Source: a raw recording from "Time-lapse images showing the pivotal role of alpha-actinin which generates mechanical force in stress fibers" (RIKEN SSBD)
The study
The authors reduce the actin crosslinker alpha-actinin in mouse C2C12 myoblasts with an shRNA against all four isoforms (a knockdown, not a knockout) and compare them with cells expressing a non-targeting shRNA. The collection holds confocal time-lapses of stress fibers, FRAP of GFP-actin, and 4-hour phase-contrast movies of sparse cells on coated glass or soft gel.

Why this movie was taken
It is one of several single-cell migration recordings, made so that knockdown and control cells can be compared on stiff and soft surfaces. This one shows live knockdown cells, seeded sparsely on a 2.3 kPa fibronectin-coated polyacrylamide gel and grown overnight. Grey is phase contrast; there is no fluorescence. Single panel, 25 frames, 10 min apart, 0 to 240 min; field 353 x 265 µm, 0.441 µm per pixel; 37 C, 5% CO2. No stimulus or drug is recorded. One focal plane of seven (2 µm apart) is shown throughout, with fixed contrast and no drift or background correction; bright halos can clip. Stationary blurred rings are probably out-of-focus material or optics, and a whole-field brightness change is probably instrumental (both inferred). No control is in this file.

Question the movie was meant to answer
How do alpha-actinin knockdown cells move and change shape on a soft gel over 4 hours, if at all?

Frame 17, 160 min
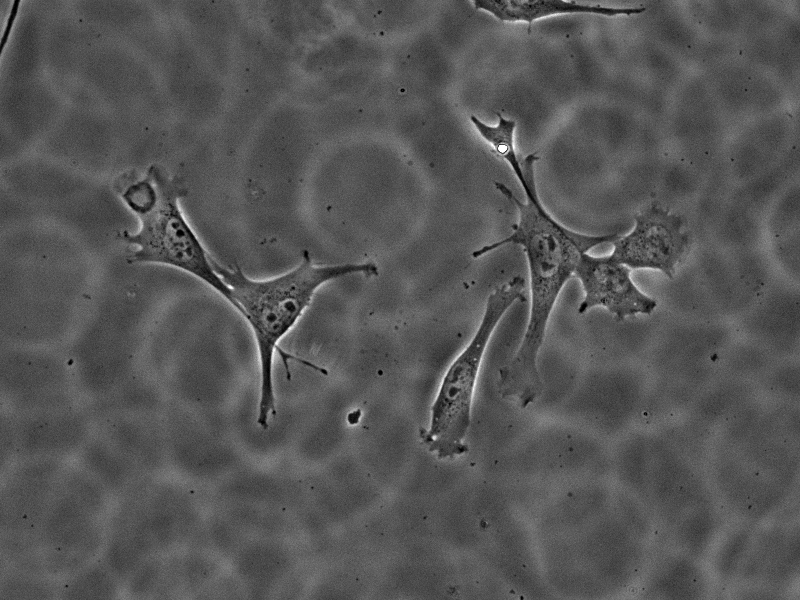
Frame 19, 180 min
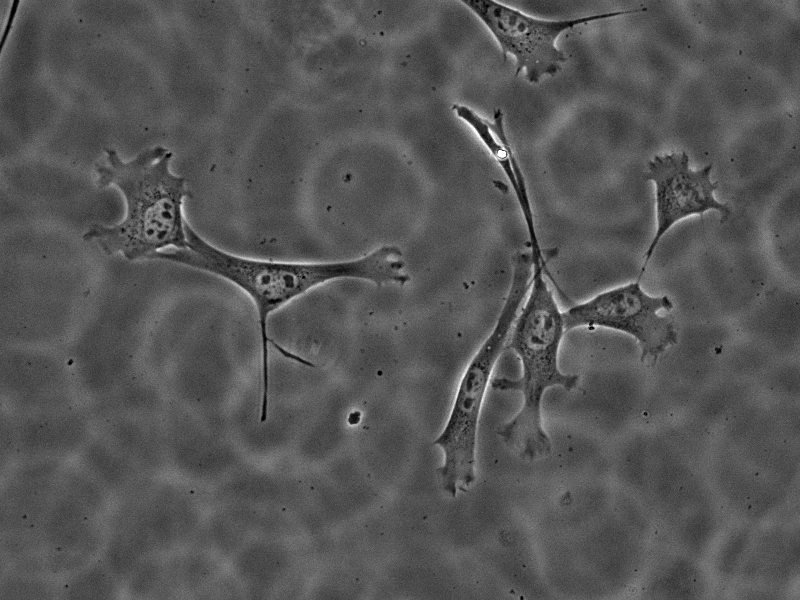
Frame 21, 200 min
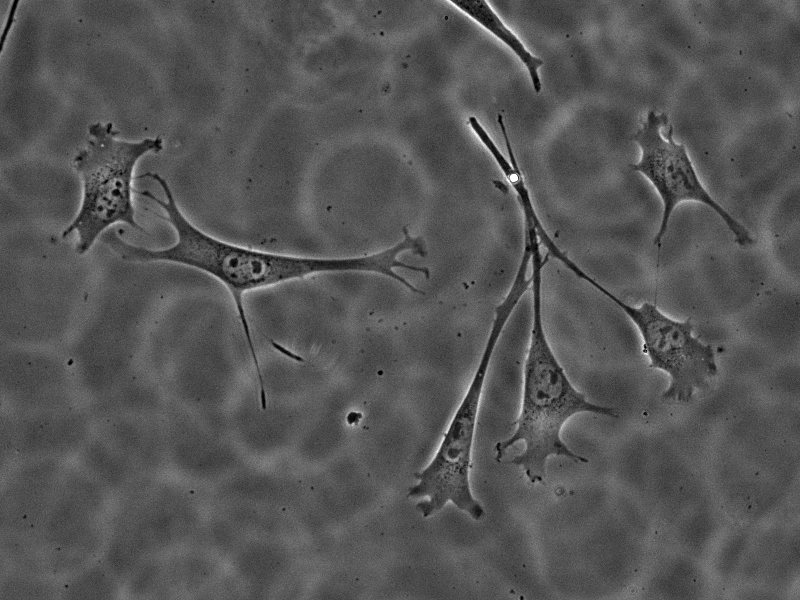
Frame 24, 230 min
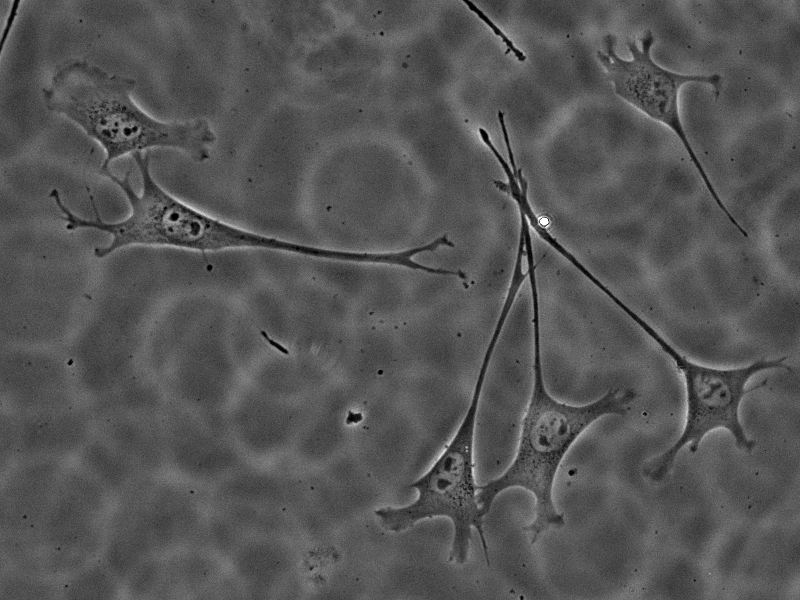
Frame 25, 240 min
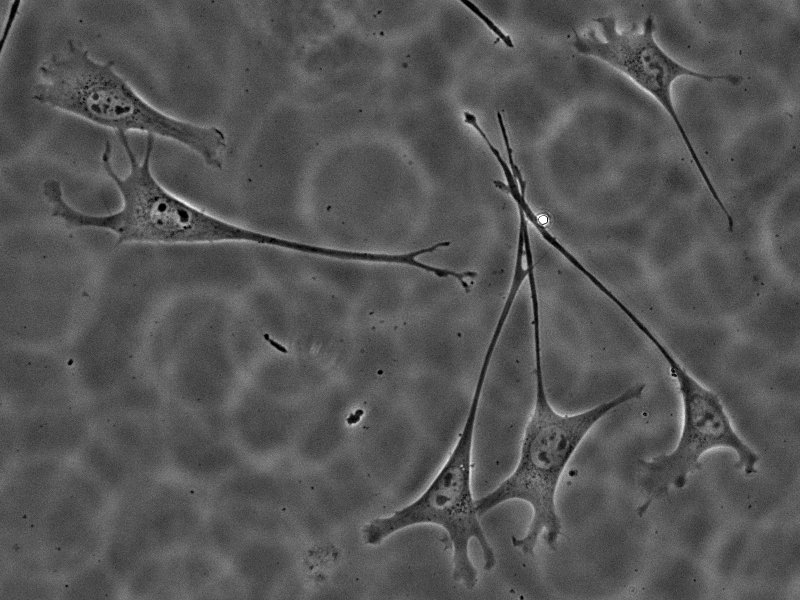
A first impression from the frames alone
A 'trailing tail' whose tip keeps growing backward while the cell body moves the other way. Frames: from 170 to 240 min this cell's nucleus moves roughly 60 µm toward the outer left daughter. Over the same time, the forked tip of the opposite arm advances about 40 µm the other way, so the nucleus-to-tip distance goes from about 45 to about 135 µm (my estimates from the contact sheets). The tip stays branched and changes its prongs. A large share of this tail therefore comes from outgrowth at its end, not from failed rear release. The notes treated long tails mostly as attachments not yet released. Inference: the cell is pulled out from two active ends, and the old leading arm became the rear without ceasing to protrude. If common, tail length in this knockdown comparison would mix rear retention with bipolar protrusion.

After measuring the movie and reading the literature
Rear arm keeps growing as cell moves away
In one muscle-precursor cell on soft gel, the arm trailing behind kept growing backward at its forked tip while the nucleus moved forward, but at least one cell in each of two control movies did the same, so this looks like ordinary behaviour of a cell with several active ends.

First, what was not tested. No blind count of arms was made, so nothing here says whether the knockdown changes the frequency of this behaviour, and there is no actin, adhesion or traction image to give a mechanism.

A crawling cell's long tail is usually read as a rear that has not let go. The first reader proposed that in this alpha-actinin knockdown myoblast much of the tail was built by outgrowth at its far end. For one arm of one cell the measurement holds. Between 170 and 240 min the nucleus moves 61 µm toward its neighbour while the longest prong of the opposite arm reaches 39 µm the other way; the distance between them rises from about 48 to 138 µm, about 41% of it from the tip. Stage drift is under 0.2 px and specks clear of the cell stay within about 1 px. The display uses one plane throughout, so focus or projection did not create it. The same cell's lower arm keeps a fixed tip and then releases.

Several measurements limit the claim. Of three prongs only one kept advancing. From 190 min the fork base moves only 9 µm while the longest prong gains 25. The shaft thins from 12 to 4 px, as a drawn tail does. In the last frame the tip nudges two specks, though 29 µm came before contact. And the arm was not an old front: the nucleus was already travelling left from 100 min, and the arm first appears at 140-150 min on the flank away from that travel.

The behaviour is also not a mark of the knockdown. All five other movies opened contain at least one chosen example, four clear and one weak, including both controls. One control tip grows 15 µm while its nucleus moves 22 µm away, then stops. The other advances twice and retracts twice, for a net of about zero. The knockdown examples are 13, 16 and, weakly, 28 µm.

The likeliest reading is ordinary multipolar migration: several ends protrude, the nucleus goes one way, and another arm persists for a while. Contact with the neighbour and release of the lower arm may help move the nucleus; neither explains the outward tip.

The record has no paper text and the likely source is unreadable here. The nearest paper opened describes competing arms, with losing arms still active, in branched cells on networks. What remains is one measured instance in C2C12 on a uniform gel and a caution: tail length can mix body advance with tip advance, in controls as well as knockdowns.

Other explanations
1. Pure retained tail: rejected as sole cause for this arm, since the tip advances over fixed specks; about 3%. It fits the lower arm of the same cell, and 59% of the lengthening is still nuclear advance.
2. Gel, stage or focus movement: specks clear of the cell move under about 1 px, and the displayed plane is constant; about 1%.
3. The nucleus is pulled by contact with the left neighbour, to which fine arms stay attached. Compatible, not excluded, does not explain the outward tip; about 45% that it contributes.
4. Release of the lower arm at frames 21-22 frees the nucleus (steps of about 14, 20, 33, 26, 17, 17 px from frame 19 on). Compatible; one event; about 35% that it contributes.
5. Knockdown-specific loss of rear definition: not supported, since 2 of 2 control movies show the behaviour. A difference in frequency is untested; about 7%.
6. Former front that became the rear: counted against by the nuclear path; about 5%.
7. Respreading after division: possible contributor here and in 0207_11, but the control 0204_4 case precedes division.

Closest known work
PMC12757058 (opened in part), the nearest: branched endothelial cells and macrophages on hexagonal networks; arms compete, losing arms show seesaw oscillations of protrusive activity, cells elongate and snap. Same: several active ends, a losing arm that still protrudes. Differs: patterned network, other cells. Left as new: only the instance, C2C12 on uniform soft gel with a measured split of tip and nuclear advance.
PMC5662575 (opened in part): myosin II restricts protrusion and helps define the rear; inhibited cells are more protrusive. Differs: drugs, aligned fibres, HT-1080.
PMC11347286 (opened in part): same lab's review, same knockdown cells; speed and traction, no tails in the passages read.
PMC9958379 (not readable): probable source.
PMC7463699, PMC10881163 (abstracts only): non-protruding rear and FAK; Cdc42 at the keratinocyte trailing edge.

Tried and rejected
Tests run: registration for drift; speck tracking for gel movement, which rejects substrate movement except very close to the cell edge, where fits failed; nuclear path before frame 18, which came out against the former-front reading; the same event in controls, which came out against knockdown specificity. Registration in 0207_1 failed.
Tests needed but not run, with no calls left for them: a blind count of all arms in both conditions; a second independent reading or automatic tip tracking. Not possible with these files: LifeAct, paxillin, gel beads.
Could the processing have made it? One of seven planes is shown and 10 min steps are used. A focus change could hide or reveal a thin prong, but the main movie uses one plane throughout and the specks stay sharp and fixed; 0207_2 changes plane at frame 3, before the frames used. There is no projection or averaging. Prong-by-prong identity between frames could be misread at 10 min steps; the outward position of the end could not be wrong by 39 µm. Focus at the control 0204_4 start is softer, so its first tip reading is less certain.
Lineage of this cell is left open: the two middle cells overlap in frames 9-12. Last search refused.

